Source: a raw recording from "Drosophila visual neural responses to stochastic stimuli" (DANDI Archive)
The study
The authors image neurons of the motion-detection circuit in the optic lobe of living fruit flies by two-photon microscopy during visual stimulation. They alter ion channel expression in single cell types to ask how input timing sets the speed tuning of motion detection. Mi1 is an excitatory medulla input to the direction-selective T4 cells.

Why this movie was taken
It is one of many recordings of Mi1 voltage, here from a female control fly with no manipulation listed; other flies express the sodium channel NaChBac in Mi1. It was not chosen for what it shows and may be uneventful. Single grey panel: fluorescence of ArcLight, a voltage indicator that dims slightly on depolarisation, in Mi1 neurons (excitation 930 nm). The clip is an excerpt (raw frames 6651-7430 of 8497), 0 to 59.69 s, 195 frames, each averaging 4 raw frames (about 0.31 s at the stated 13 Hz; the file's series header says 3 Hz, taken to be an error). Stimulus content and times are not stored. Frames appear already motion-corrected, which can leave black margins and jumps; smoothed by 1 px, fixed contrast, no bleaching correction, enlarged 2x. Voltage signals may be too small to see; horizontal stripes or uniform flicker are probably stray stimulus light. Scale not recorded; orientation may be rotated or mirrored.

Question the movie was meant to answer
Does Mi1 ArcLight fluorescence change over time during a visual-stimulus session in a control fly, and if so, where and how?

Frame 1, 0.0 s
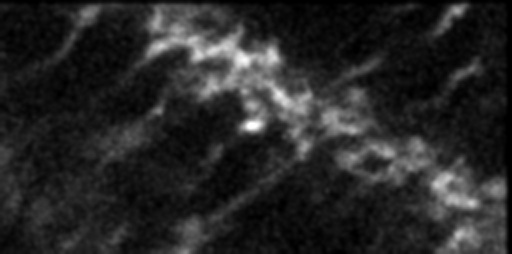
Mi1 neurons repeat once per column across the fly's medulla, each relaying brightness from one point in visual space. From other work, light increments hyperpolarise the lamina neuron L1, whose inhibitory glutamate output then falls, which helps Mi1 depolarise; GABAergic inhibition also shapes this ON response, because Mi1 still responds when it alone loses its glutamate-gated chloride channel (PMC6845231). Mi1 carries the ON signal largely as graded voltage and releases acetylcholine onto T4 dendrites in layer M10, where its timing relative to neighbouring inputs helps set T4's direction and speed tuning. Mi1 arborises mainly in M1, M5 and M9/10.

Here the labelled membranes form a band of knotted, partly ring-shaped arbors, probably neighbouring Mi1 cells spreading within one medulla layer. Thin neurites run across the band's axis on both sides, as expected of column-spanning axons or cell-body fibres; one leads to a fainter patch that may be another arbor layer. Which layer this is cannot be settled from the frame. The brightest spot, beside the band, could be densely packed membrane or a deposit of indicator, so its intensity does not imply activity.

ArcLight brightness also reflects expression and membrane density, so this frame gives a structural baseline, not a voltage. With NaChBac absent, the test is whether native conductances produce brief dimming on depolarisation, or brightening on hyperpolarisation, in these arbors.

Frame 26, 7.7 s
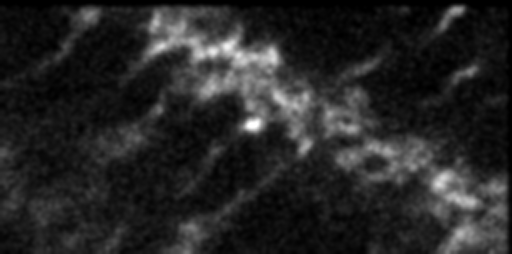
The Mi1 arbors rise and fall in brightness together while keeping their pattern. The band brightens over the first 0.9 s, then loses about 15% by 1.5 s, and the thin neurites, the brightest spot and the faint label around them lose similar fractions. A depolarisation shared by all columns would dim ArcLight in this way. In other Mi1 ArcLight recordings flies saw full-field flicker (PMC6823504), which would drive columns together, but what this fly saw is not stored. A fluctuation in excitation or detection would look the same, and a 15% loss is probably too large for voltage alone. No single column or stretch of the band changes separately in a sustained way, though a response of a few percent in one column would be hidden.

What varies from place to place is how much of each thin neurite is visible. The short process below the bright spot lengthens and shortens, and those on the opposite side of the band gain and lose faint extensions. Such reversible changes fit slight brain movement through the thin optical section better than growth or voltage. The ring beyond the band's middle keeps its dark core, probably unlabelled processes of other cells that the Mi1 branches surround.

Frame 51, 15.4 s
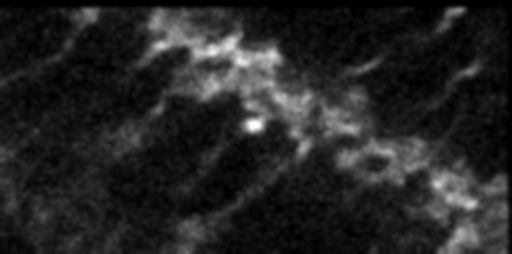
The Mi1 arbors keep flickering as one. They brighten to about 9% above average at 8.9 s and lose about 11% within the next 0.3 s, across the band, the bright spot and the long neurite alike. Shared voltage could contribute, but so could a change in excitation or detection. Fine detail varies separately: the branches are soft at 10.2 and 11.4–11.7 s and crisp from 12.0 s, yet at 11.7 s the band is brighter than average and at 12.0 s it is dimmer. Focus therefore explains the blurring but not the brightness. A graded response of a few percent, differing from column to column, could still be hidden.

The shifting section does reveal more of the wiring. Two bright neurite segments on the side of the band away from the bright spot become joined by a faint thread at 14.2–15.4 s, so they are probably one process weaving through the plane, and its neighbour can be followed farther toward the band. On the other side, the long neurite still runs from a knot in the band to the fainter patch. This fits Mi1's columnar form, in which one axon links arbors in several layers and can carry graded voltage between them.

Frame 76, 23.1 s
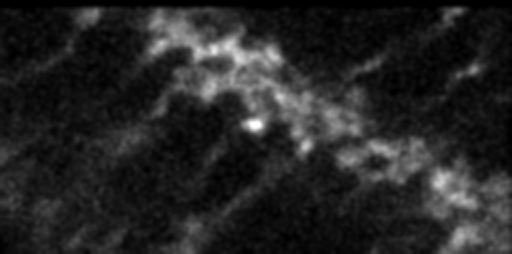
The Mi1 arbors flicker together again. The whole labelled field is about 7% above average at 21.2 s, near average at 21.8 s, and 5% below it at 23.1 s, with a partial recovery at 22.8 s in between. The ridge of brightest branches follows this course. Shared depolarisation would dim ArcLight in this way, but so would a fluctuation in excitation or detection. Movement is a weaker explanation here, because once the shared dimming is allowed for, the branch pattern at 23.1 s is no more altered than in ordinary frames. The clearest change of section comes earlier and briefly, at 21.2–21.5 s.

Small local differences remain. At 23.1 s the long neurite's link to its knot is faint and the dark gap between two clusters farther along the band is slightly fuller. The cluster may therefore be continuous with its neighbour, as expected if adjacent Mi1 cells spread until their branches meet within a layer, though the difference is close to the frame-to-frame noise. The dark-cored ring persists throughout.

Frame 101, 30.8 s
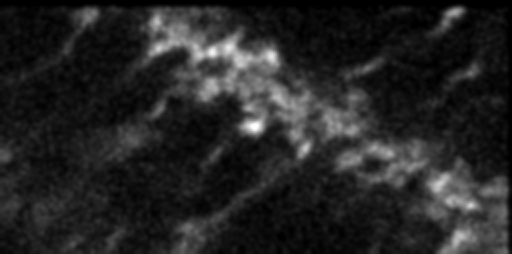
The Mi1 arbors go through a longer shared dimming. Their brightness is back above average at 24.3 s, falls by about 14% by 25.5 s in ridge, knots, neurites and faint surrounding label, and stays below average until about 27 s. Such a trough could reflect depolarisation shared by many columns, but its similar size over bright and faint label fits a fluctuation in excitation or detection equally well. Allowing for it, the arrangement of branches at 25.5 s is ordinary, so brain movement is not the main cause. From 29.5 to 30.8 s the knots look sharp while overall brightness still fluctuates by about 10%.

Movement does affect fine detail. The long neurite's link to its knot is clear at 25.5 s, blurs at 27.1 s and is clear again at 30.8 s. A short, curved strand now repeatedly joins the brightest spot to the band. The spot is therefore probably part of a Mi1 branch, such as a swelling or folded membrane, rather than an isolated deposit, though aggregated indicator inside the branch remains possible. Across the band, a faint thread at 27.1–28.3 s again bridges two neurite segments, supporting the earlier reading of one process weaving through the plane.

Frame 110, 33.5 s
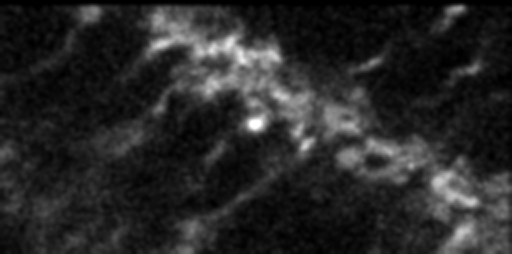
The Mi1 arbors dim together to about 8% below average at 31.4 s and regain about 13% by 32.0 s, the thin neurites fading and returning with the band. A brief shared depolarisation would do this to ArcLight, and so would a dip in excitation or detection. A focus shift fits less well, because at 31.4 s the branch pattern is the usual one apart from its lower brightness; the section had briefly moved one frame earlier, at 31.1 s. A graded response of a few percent in single columns could still be present.

The section now shows more of the repeating architecture. From 32.6 s, clearest at 33.5 s, the cluster next to the dark-cored ring has a smaller dark centre of its own. Mi1 branches may therefore surround unlabelled processes in neighbouring columns too, although two rings cannot establish the column spacing. On the bright spot's side, a short neurite segment becomes traceable up to the band's edge and toward a diffuse patch of label. It is probably another Mi1 process crossing between layers, revealed by the changing depth rather than by growth.

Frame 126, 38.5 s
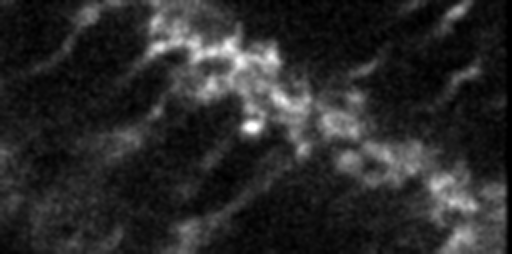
The Mi1 arbors brighten together, by about 14% between 36.6 and 37.8 s, and stay bright to 38.5 s; a single-frame rise of similar size comes at 36.3 s. Shared hyperpolarisation would brighten ArcLight, but so would higher excitation or detection, and the rise is large for graded voltage. Movement adds local changes at its end: from 38.2 to 38.5 s the knot meeting the long neurite loses about 20% although the ridge does not dim, the neurite's link to it blurs, and the field shifts. These uneven changes point to a slightly different depth. A response of a few percent in single columns could remain hidden.

The shifting section shows how open these arbors are. Branches below the bright ridge enclose a dark pocket, clearer from 36.0 s, resembling the gaps seen farther along the band. Mi1 membranes are therefore probably interleaved with unlabelled processes of other neurons or glia. The original ring's core is partly filled at 38.5 s, and its neighbour's small centre is less distinct, which weakens the idea that these gaps are continuous columns of unlabelled processes; some may be local spaces between branches.

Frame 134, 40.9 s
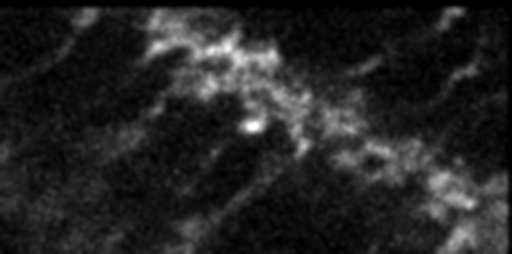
The Mi1 arbors dim across the whole band after 39.7 s, by about 14% at 40.9 s. Ridge, clusters, bright spot, thin neurites and the faint label between them all lose between 6 and 18%, ending the bright spell that began near 37.8 s. A shared depolarisation could do this to ArcLight, but a fall in excitation or detection fits as well and the size is large for voltage alone. The brain does shift at 40.0–40.3 s, back to the position it held for most of the earlier minute, yet the branch pattern at 40.9 s matches its usual form once the dimming is allowed for. A change of depth is therefore unlikely to be the main cause.

Before the dimming, at 38.8 s, a faint strand joins the bright spot to the short process below it. This strengthens the reading that the spot is part of a Mi1 neurite leading out of the band. Across the band, another neurite can be followed nearly to the arbors at 39.7 s. The original ring's core is dark again from 39.4 s, so its partial filling at 38.5 s was weak evidence against a continuous unlabelled core.

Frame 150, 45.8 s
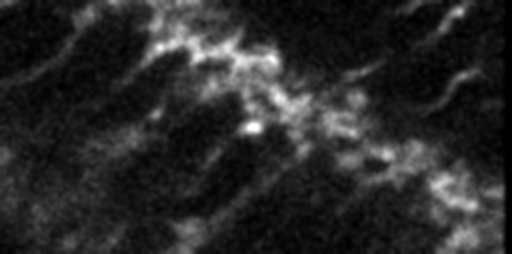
The Mi1 arbors first recover together, regaining about 12% by 41.5 s, then stay mostly 2–7% below average from 42.2 to 44.6 s and are bright again at 45.8 s. The 41.5 s recovery lifts every part of the band, so shared voltage or a fluctuation in excitation or detection could cause it. The last step is different. Between 44.9 and 45.8 s the ridge brightens by about 10% while the knot at the long neurite loses about 25% and the branches between ridge and bright spot lose about 12%; the blank margin beyond the ridge closes and the thin neurites across the band sharpen. Neighbouring cells could differ in voltage, but this change in visible branches favours the brain moving to another depth.

At 45.8 s, a process extends farther from the ridge's end, and a faint one appears beside the original ring, on the bright spot's side of the band. With the long neurite and the process below the bright spot, they make a series of roughly parallel fibres leaving the band, as expected if each Mi1 sends its axon along its own column. At 44.9 s the faint thread again joins the two segments on the other side, further supporting a single process.

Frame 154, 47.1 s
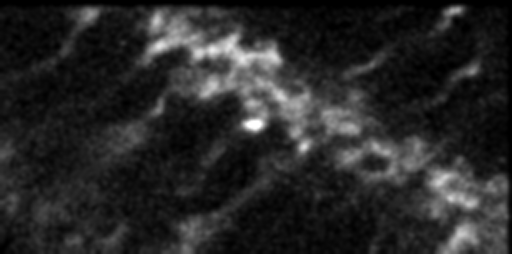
The Mi1 arbors hold a steady shared brightness, about 3–5% above average, from 46.2 to 47.1 s, with only small local differences. Since 45.8 s the knot at the long neurite has regained about a quarter of its brightness relative to the band, while the ridge softens by only a few percent. Opposite voltages in neighbouring cells could do this, with ArcLight dimming on depolarisation and brightening on hyperpolarisation. Yet the long neurite, traceable to the knot at 46.8 s, loses that link at 47.1 s and a blank margin opens beyond the ridge as the brain shifts. A return to the more usual depth is likelier.

The new section closes the original ring more completely around a wider dark core, favouring a real unlabelled space there. On the bright spot's side, the short neurite segment now joins the band's edge by a bent strand, supporting its reading as a Mi1 process entering this layer. The faint process beside the ring at 45.8 s is now barely traceable, so it remains only modest evidence for the parallel fibre series.

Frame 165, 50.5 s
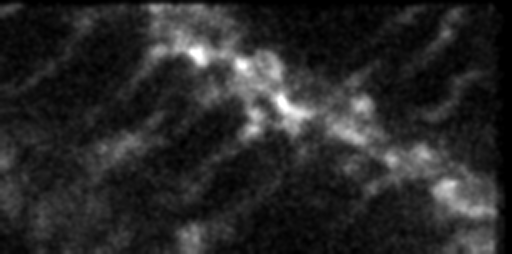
The Mi1 arbors keep nearly the same pattern until 50.2 s, then look very different by 50.5 s. Before that their shared flicker continues: the field is about 10% below average at 48.6 s, stays dim to 49.5 s, and gains about 13% everywhere in one step at 49.8 s, as shared voltage or a fluctuation in excitation or detection could cause. Neither explains 50.5 s, because total brightness barely changes while its distribution does: the brightest spot falls to the level of nearby branches, the knot at the long neurite halves, new intense knots appear along the ridge and the band narrows. A wide blank margin opens too, so the brain probably jolted, bringing a different depth of these arbors into the section, perhaps through a movement of the fly.

The new depth shows more wiring. Where the bright spot was, a small forked branch joins the band to a long thin process, strengthening the reading that the spot sits on a Mi1 neurite. Several roughly parallel fibres now run out on both sides, including a short one near the original ring, which revives the case for column-aligned processes. The ring itself no longer closes, so its unlabelled core is probably bounded by Mi1 branches only over a limited depth.

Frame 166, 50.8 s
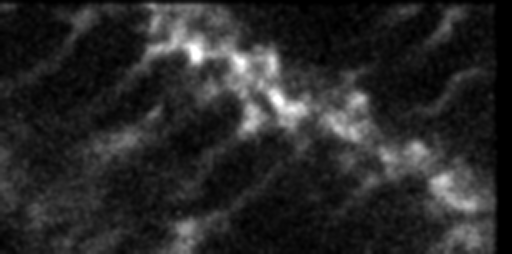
The Mi1 arbors keep most of the arrangement exposed by the jolt, so the brain has not snapped back to its earlier depth within 0.3 s. The intense ridge knots persist while the band shifts slightly and its fine branches rearrange, which points to residual movement. No coordinated dimming or brightening suggests a voltage response, though one of a few percent could be hidden.

The slightly different section separates the membranes better. A cleft now clearly divides the central bright knot from the cluster beside it, and a rounded patch farther along the ridge resolves into two bright sides around a darker centre, probably branches enclosing unlabelled processes. One long neurite is easier to follow from near the band's edge to a patch of label well away from it. This fits a Mi1 axon linking arbors in different layers, although a single section cannot prove continuity.

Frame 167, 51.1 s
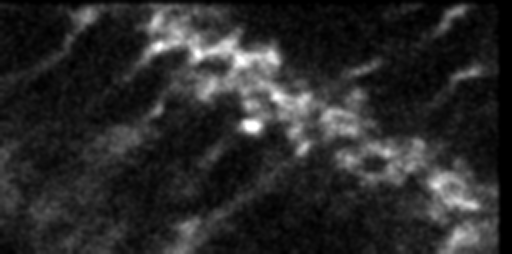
The Mi1 arbors come back to nearly their pre-jolt pattern within about 0.3 s, so the brain has probably sprung back toward its earlier depth, as expected after a brief movement by the fly. ArcLight's small voltage response could not restore so much structure: the brightest spot reappears, the isolated ridge knots rejoin into a continuous strand, and the original ring closes around its dark core again. A small voltage change across this jump cannot be assessed.

The return also works as a depth test. The ring's unlabelled core and the smaller dark centre in its neighbour both recover, so these are stable spaces between Mi1 branches, though bounded only over a limited depth. The bright spot reappears at the end of the branch seen during the jolt, with the short process below it, which fits a compact swelling or indicator deposit on a Mi1 neurite. The long neurite stays traceable at both depths and now approaches a knot at the band's edge, supporting a continuous link.

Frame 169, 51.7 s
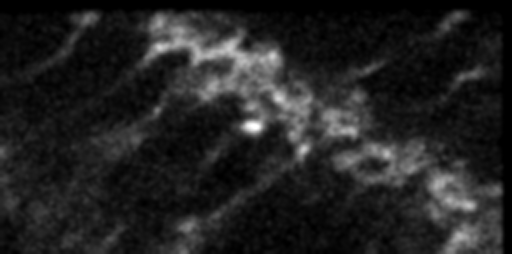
The Mi1 arbors dim together by about 18% within 0.6 s, reaching about 10% below average at 51.7 s, while the brain is still shifting after the jolt. Ridge, clusters, bright spot, thin neurites and faint surrounding label nearly all lose a similar fraction, so the ridge looks softer and more even. A shared depolarisation would dim ArcLight, but the loss is probably too large for that alone, and a fall in excitation or detection fits its uniformity. A blank margin widens beyond the ridge, yet the branch pattern stays close to the pre-jolt one, so a change of depth can account for only part of the dimming.

Despite the lower brightness, the fibres leaving the band are easy to follow. The long neurite now runs almost unbroken from its knot at the band's edge to the distant patch, strengthening the reading of a Mi1 axon linking arbor layers. Beside it, the short segment curves from the band toward the diffuse label, and another faint fibre continues from the ridge's end on a similar course. These support the column-aligned series. The original ring keeps its dark core.

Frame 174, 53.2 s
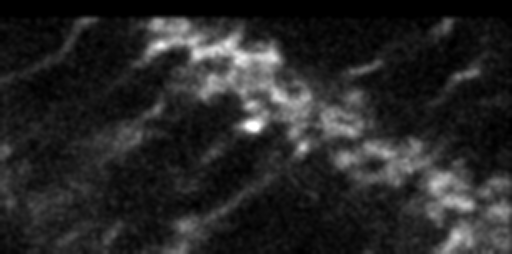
The Mi1 arbors swing together in brightness while the brain settles after the jolt. The field climbs from its low at 51.7 s to slightly above average at 52.3 s, loses about 11% by 52.6 s and regains about 15% by 53.2 s. These quick reversals argue against a lasting shared depolarisation; brief shared voltage changes or fluctuations in excitation or detection remain possible. Movement contributes too, because at 52.6 s the knot and the original ring do not dim with the ridge. The shift tracked by the blank margins grows until about 52.3 s and then nearly levels off, so fast recoil has probably given way to slow settling at a displaced position.

The long neurite's link to its knot is clear at 52.9 s but thin at 53.2 s, as expected from small depth changes. The original ring keeps its dark core throughout, and the bright spot remains close to the short process below it, consistent with both being stable parts of the arbor's structure.

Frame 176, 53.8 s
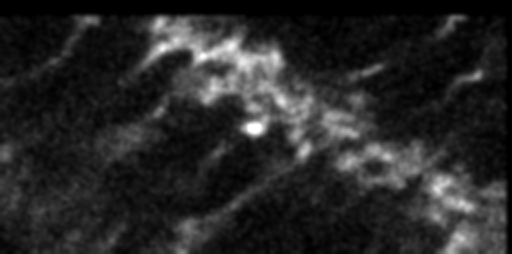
The Mi1 arbors brighten slightly together, by about 4% from 53.2 to 53.8 s, and the brain is still drifting: a narrow blank margin opens at the far end of the band, so my suggestion at 53.2 s that it was settling was premature. Bright points shift along the ridge and the knot at the long neurite gains more than the rest. Local differences in voltage could contribute, but the branches rearrange at the same time, so a slightly different depth remains likelier for these local changes.

The new section adds to the wiring. At 53.5 s a thin process leaves the band between the original ring and the next cluster, on the side away from the bright spot, and it is still faintly present at 53.8 s. A strand on the same course was briefly visible at 38.2 and 44.9 s, so this is probably one stable process that slips in and out of the section. It is a different fibre from the one beside the ring at 45.8 s, which leaves on the opposite side. The long neurite again reaches its knot. The original ring's unlabelled core stays open and sharpens, while a small loop nearer the ridge dissolves, so that loop was probably only a local gap between branches.

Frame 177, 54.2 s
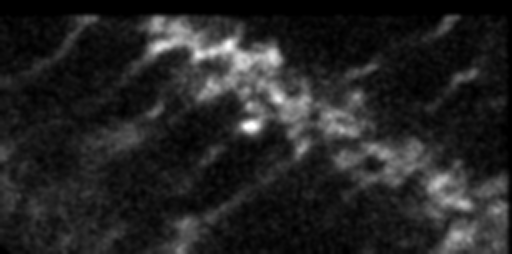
The Mi1 arbors dim by about 13% within 0.3 s, one of the larger shared steps so far, though within the range of the earlier flicker. A shared depolarisation would dim ArcLight in this way, and a fall in excitation or detection would too. The loss is not even, however: it is about 10% along the ridge but above 20% at the knot of the long neurite and around the original ring, while the diffuse patch on the bright spot's side hardly changes. The structures also shift slightly together, the thin process between the ring and the next cluster is lost, and a faint strand appears on the ring's opposite side. Continued drift through depth therefore probably adds to a shared change, with any voltage part unresolved.

The fibre beyond the ridge's end stays smooth and continuous as the band dims. The long neurite still reaches its weakened knot, so that link does not depend on the knot being bright. The ring's unlabelled core stays dark, though its border is less even, consistent with Mi1 branches enclosing it incompletely at this depth.

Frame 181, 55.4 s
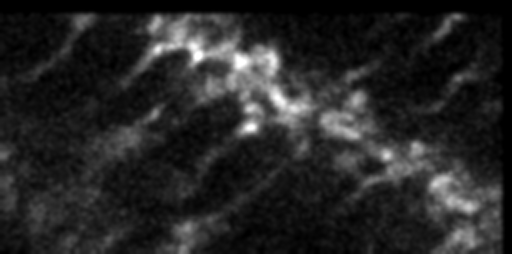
The Mi1 arbors first brighten together, by about 13% between 54.2 and 54.8 s, again as shared voltage or a fluctuation in excitation or detection could cause, and their detail is soft at 54.8 s. By 55.4 s total brightness has hardly changed, but the ridge separates into brighter, sharper knots while the knot at the long neurite loses about 30% and the original ring about 15%. Hyperpolarised and depolarised neighbours could brighten and dim ArcLight in opposite directions, but the branch outlines change as well and the blank margin at the band's far end widens. The brain has probably moved a further step in depth, the largest change of section since it sprang back at 51.1 s, with any response of a few percent hidden.

The new depth makes the fibres clearer. The strand that was faint beside the ring at 54.2 s now runs from the ring's edge out of the band, roughly parallel to the long neurite and along the course seen at 45.8 s, so it is probably another Mi1 process. A curved strand joins the brightest spot to the band, and the short process now continues almost from the spot, strengthening the reading that the spot lies along a Mi1 neurite. The ring is now open on one side, which again suggests that Mi1 branches enclose its core only over a limited depth.

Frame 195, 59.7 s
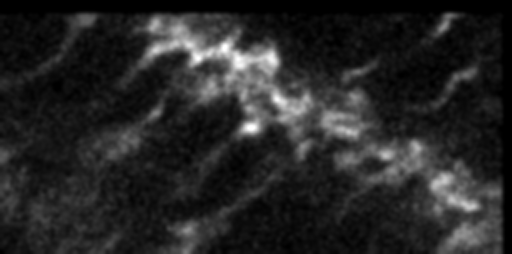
The Mi1 arbors end the excerpt with their shared flicker continuing but no change that can be assigned to voltage. The field is about 10% above average at 56.3 s, near average from 57.2 to 58.8 s and 8% above it at 59.1 s, no larger than the earlier flicker. The blank margins barely change over these 4.3 s, so the brain has probably settled, but at a displaced depth: relative to the rest of the band, the knot at the long neurite stays about 30% dimmer and the bright spot and ring about 10% dimmer than before the jolt. This lasting local dimming follows the change of section, so it is not evidence of depolarisation.

With the section steadier, the original ring closes again around its dark core by 57.5 s and stays recognisable to 59.7 s, so its opening at 55.4 s was a small depth effect. The short process runs almost into the bright spot at 56.9 s, further supporting a shared Mi1 neurite. The fibre beyond the ridge's end can be followed farther, while the strand beside the ring fades but remains traceable.

Across the minute, changes in visible branches follow movement, whereas the shared flicker mostly does not. Whether that flicker contains Mi1 voltage cannot be decided without the stimulus times.

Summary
Mi1 neurons carry the ON signal through each medulla column. From other work, light increments relieve glutamatergic inhibition from L1, with GABAergic inhibition also involved (PMC6845231); Mi1 depolarises in a largely graded way, and its acetylcholine release onto T4 dendrites contributes to motion timing. ArcLight here outlines a band of Mi1 arbors, probably neighbouring cells meeting within one medulla layer, with thin neurites leaving on both sides. Two kinds of change run through the minute. The whole labelled field flickers together, with a standard deviation of about 4–5% and steps of 10–18% within 0.3–0.6 s (dim at 1.5, 25.5, 48.6 and 51.7 s, bright at 8.9 and 37.8–39.7 s). Separately, branches and neurites come and go as the brain moves through the section, clearest at 21.2, 38.2–38.5 and 44.9–45.8 s. Near 50.5 s a larger jolt, perhaps from the fly moving, exposed different branches; most of the earlier pattern returned by 51.1 s, but a further step at 55.4 s left the section displaced, with some structures dimmer to the end. The main arbors remain recognisable throughout, with no overall dimming that lasts.

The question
Mi1 ArcLight fluorescence does change over time, but the movie answers only partly. Most brightness change is shared: ridge, clusters, ring, neurites and faint surrounding label change by similar fractions, usually with the branch pattern unaltered, as at 25.5, 31.4 and 40.9 s. Movement therefore does not explain most of it, and stray light, which would add equally everywhere, fits poorly. Depolarisation shared by columns could contribute, especially under full-field flicker as used in other Mi1 ArcLight recordings (PMC6823504), but fluctuating excitation or detection fits as well and better suits the largest steps. Local changes, such as at the long neurite's knot, follow movement. A response of a few percent in one column would be hidden. Without stimulus times, whether and where Mi1 responded stays open; this is not evidence of silence.

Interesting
1. The shared flicker fades from one moment to the next within about a second. It could be synchronous Mi1 voltage or an instrument fluctuation. Confidence: high that it is shared, low for its cause. Test: align it with the stimulus, and record a voltage-insensitive marker alongside.

2. Mi1 branches surround a dark core at 0, 33.5 and 47.1 s, still recognisable at 59.7 s but open at 50.5 s. It could hold unlabelled columnar processes or glia, enclosed over a limited depth. Confidence: high for a real gap, low for its contents. Test: image a depth stack with a second label for T4, other columnar neurons or glia, or compare with the connectome.

3. The brightest spot sits at the end of a short process, most clearly near 56.9 and 59.7 s, and its site joined a long process at 50.5 s. It may be a Mi1 swelling, folded membrane or aggregated indicator. Confidence: moderate for the link, low for its nature. Test: label single Mi1 cells with a different membrane marker.

4. The long neurite repeatedly links a band knot to a distant patch, possibly a Mi1 axon joining two layers. Confidence: moderate. Test: trace single cells, then record both sites quickly during timed flashes to compare voltage amplitude and delay.

